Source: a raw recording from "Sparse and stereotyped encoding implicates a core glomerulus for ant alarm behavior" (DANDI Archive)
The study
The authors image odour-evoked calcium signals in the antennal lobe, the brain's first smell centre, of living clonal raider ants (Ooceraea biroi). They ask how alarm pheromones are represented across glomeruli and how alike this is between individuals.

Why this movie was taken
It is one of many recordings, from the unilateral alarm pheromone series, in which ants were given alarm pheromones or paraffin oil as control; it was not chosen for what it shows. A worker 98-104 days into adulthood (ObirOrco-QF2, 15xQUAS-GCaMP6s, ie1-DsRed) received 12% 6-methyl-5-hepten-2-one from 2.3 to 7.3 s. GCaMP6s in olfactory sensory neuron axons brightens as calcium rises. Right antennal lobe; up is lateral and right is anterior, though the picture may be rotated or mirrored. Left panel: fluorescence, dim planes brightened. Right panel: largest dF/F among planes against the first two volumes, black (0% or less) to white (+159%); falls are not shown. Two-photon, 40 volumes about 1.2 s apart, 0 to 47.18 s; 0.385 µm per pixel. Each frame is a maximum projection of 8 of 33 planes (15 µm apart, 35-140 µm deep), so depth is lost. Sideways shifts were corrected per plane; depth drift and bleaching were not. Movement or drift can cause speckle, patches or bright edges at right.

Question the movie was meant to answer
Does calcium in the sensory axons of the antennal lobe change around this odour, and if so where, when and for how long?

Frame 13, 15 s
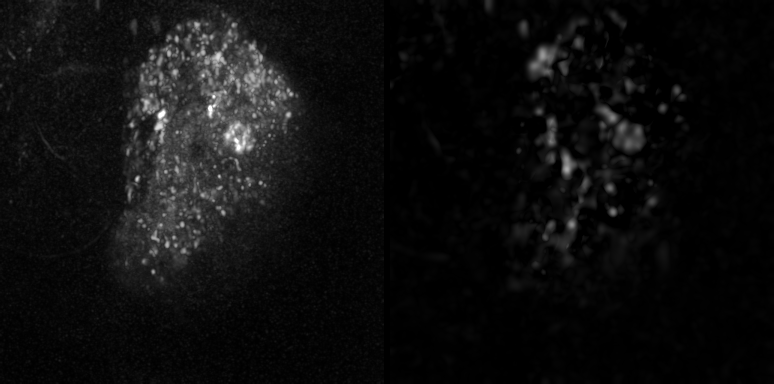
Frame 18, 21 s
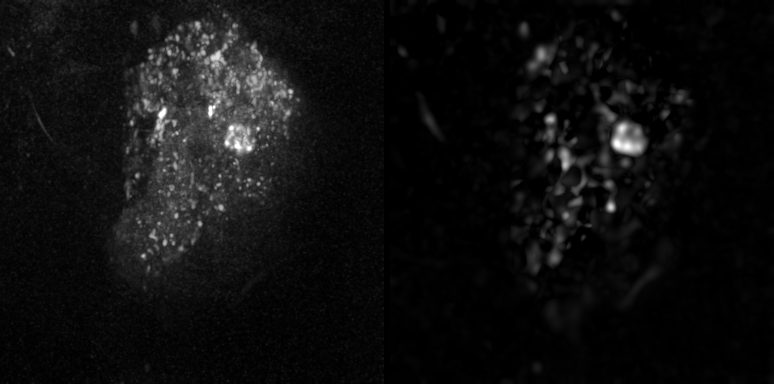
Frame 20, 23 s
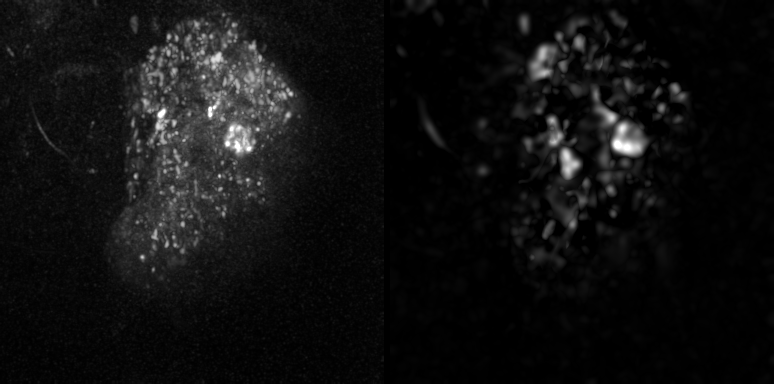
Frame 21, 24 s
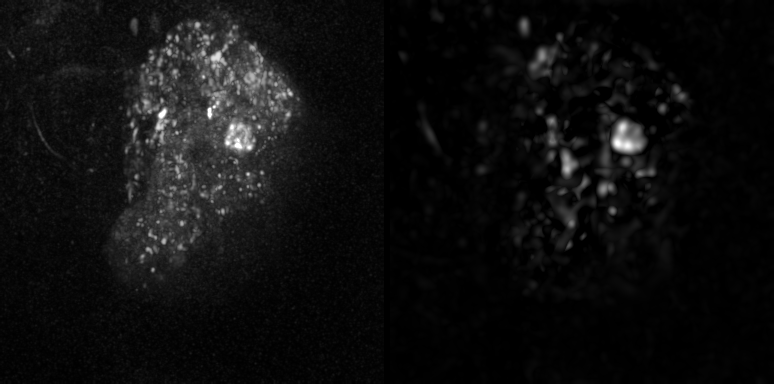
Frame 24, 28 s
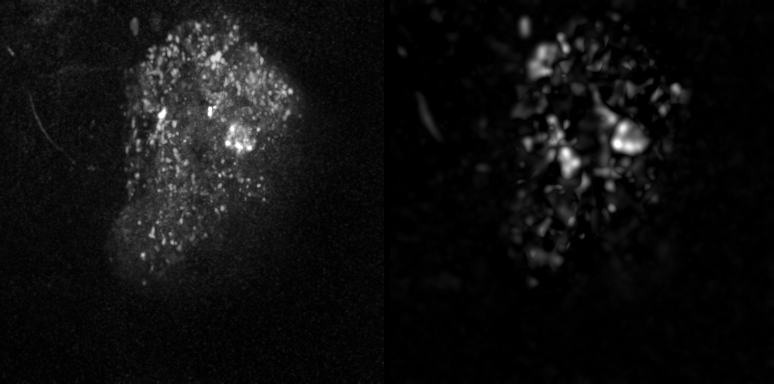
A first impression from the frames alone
One sensory glomerulus rises after the odour pulse and holds for about 35 s without decline. Seen: the glomerulus has no filled shape while odour flows. It is faint at 10 s, filled at 12 s, near plateau by about 21 s and still raised at 47 s, while the surrounding neuropil dims. Known: GCaMP6s decays within seconds, so calcium held this long needs continued drive. Inference: lingering odour, slow receptor deactivation or prolonged firing of one receptor class could produce it. Late onset and missing recovery are also what slow depth drift would produce. The earlier notes report similar slow rises in two other ants given this odour and only a weak repeat in this ant.

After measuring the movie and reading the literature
One ant smell glomerulus stays lit after odour
In all three ants examined, a five-second puff of the alarm chemical 6-methyl-5-hepten-2-one was followed by a slow brightening of sensory axons in one ball-shaped unit of the smell centre that remained until the 47-second recordings ended; drift in depth does not explain its start, and its cause is untested.

Four needed tests could not be run: paraffin trials, full-stack axial registration, odour measurement at the antenna, and ordering of trials. What follows is limited accordingly.

Seen: sensory axons in one anterior glomerulus brighten slowly around and after the nominal end of the odour pulse and remain bright. Relative to its surroundings the glomerulus goes from 1.93 to about 3.1, halfway at 13.3 s, and is still 2.90 at 47 s while the rest of the lobe dims. It declines slightly, so 'without decline' is too strong. The slow rise occurs in 3 of 3 ants given this odour and 0 of 2 trials with other alarm pheromones. By trial it is clear in 3 of 4: the same ant's repeat starts bright and adds little.

Could projection and drift have made it? Drift is plain (surround resemblance falls from 0.95 to 0.40), and a maximum projection can turn it into brightness. I therefore compared only frames with matching surroundings. The ratio still rises x1.34, x1.40 and x1.43 in the three ants, with raw signal up x1.21 to x1.39, and none of 436, 433 and 393 discs elsewhere does as much. The two other-pheromone trials give x0.89 and x0.88. In the repeat, x1.23 is not exceptional, since 16 of 416 discs equal or exceed it, one reaching x1.75. A second comparison agrees: at matched surroundings this trial reads 1.9 before the rise where the repeat reads 3.0, and the two meet at 19 s. The onset is therefore calcium, at about 0.9. The late plateau is less secure, because in the main movie well-matched late frames extend only to about 15 s.

The lateness is partly ordinary: the lab's later protocol averages peaks over frames 9-14. Yet the same ant answered 4-methyl-3-heptanol elsewhere by 3.6 s and recovered by 30 s, so neither sensor nor rig is always slow.

Untested: the cause. Lingering odour and slow receptor shut-off are about equally likely. Nearest known is a fly receptor that fires for minutes after a half-second pulse (PMC4735300), though with a fast onset. That this ant's other two trials start bright fits carry-over, but order and calibration are unknown.

The source paper could not be read and may already plot this time course. Left as new, at most, is one more case of persistent receptor-channel activity, in three ants. Interest is moderate.

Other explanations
1. Axial drift into brighter tissue. For: drift is real (0.95 to 0.40), internal pattern changes, other spots appear at different times in two trials, and one disc in the repeat reaches x1.75 in the matched test, so the test is not immune. Against: 0 of 436, 433 and 393 discs match the glomerulus in the three clear trials. As sole cause about 0.07; as contributor to late amplitude, likely.
2. Odour lingering in the line, chamber or cuticle. For: slow build-up over 10-20 s; no odour sensor. Against, weakly: responses to two other compounds on this rig decay within about 20-30 s, but those are other compounds. About 0.40.
3. Slow receptor shut-off or prolonged firing. For: receptor-specific tonic firing for minutes in flies; same-ant trials that start bright. Against: the fly case starts with a fast phasic peak, unlike this slow rise; trial order unknown. About 0.45.
4. Delivery delay. The lab's later protocol takes frames 1-5 as baseline and frames 9-14 as peak, so a peak after the nominal pulse is ordinary there. Explains part of the lateness, not the persistence.
5. Spontaneous change or time-locked handling effect independent of odour. Against: 3 of 3 ants, 0 of 2 other-pheromone trials. Paraffin trials are missing, so about 0.06.

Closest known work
Nearest opened: PMC4735300 (Boyle et al. 2016). Fly Or42b neurons fire for minutes after a 0.5 s pulse of methyl 2-propenoate, and nearly 220 s after methyl propionate; receptor-specific; masks later responses. Same: brief odour, one channel, long persistence. Differs: fly, single-unit spikes, fast phasic onset, receptor known, residual odour argued against. Left as new: a slow, persistent calcium rise in one ant glomerulus for this ketone, if the source paper does not already describe it.
PMC11265976 (opened): same lab, ant line and type of imaging; 3-hexanone response in PGb declines more slowly in old ants. This ketone is not in its imaged odour panel; no such plateau in the passages read.
PMC5960692 (opened): fly receptor axons show on, off and prolonged responses; in most glomeruli positive responses reach baseline within 20 s.
PMC2841603 (opened): Camponotus projection neurons, return over several seconds, some prolonged tonic components.
PMC3499765 (opened): dynamics depend on receptor type.
PMC9941220 (opened by word search only): no passage on this ketone found.
PMC10334690 (source): not openable.

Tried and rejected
Drift as sole cause of the onset: rejected by surround-matched frames and disc nulls. Maximum projection as source: it could mimic a rise when a brighter plane enters, and probably reshapes the late pattern, but matched surroundings and raw rises of x1.21-1.39 argue against it for the onset. Dimming of the ring as source of the ratio: rejected, raw signal rises too. Bleaching: lowers signal, cannot raise it. Saturation: 3.4% of disc pixels, caps a rise. Display scaling: maps are scaled per movie, so I used the ratio in the raw panel. Disc size: radii 8-21 px agree. Averaging over frames: single frames show the rise. The repeat as independent confirmation: rejected, 16 of 416 discs do as well. Carry-over as fact: rejected, trial order unknown.

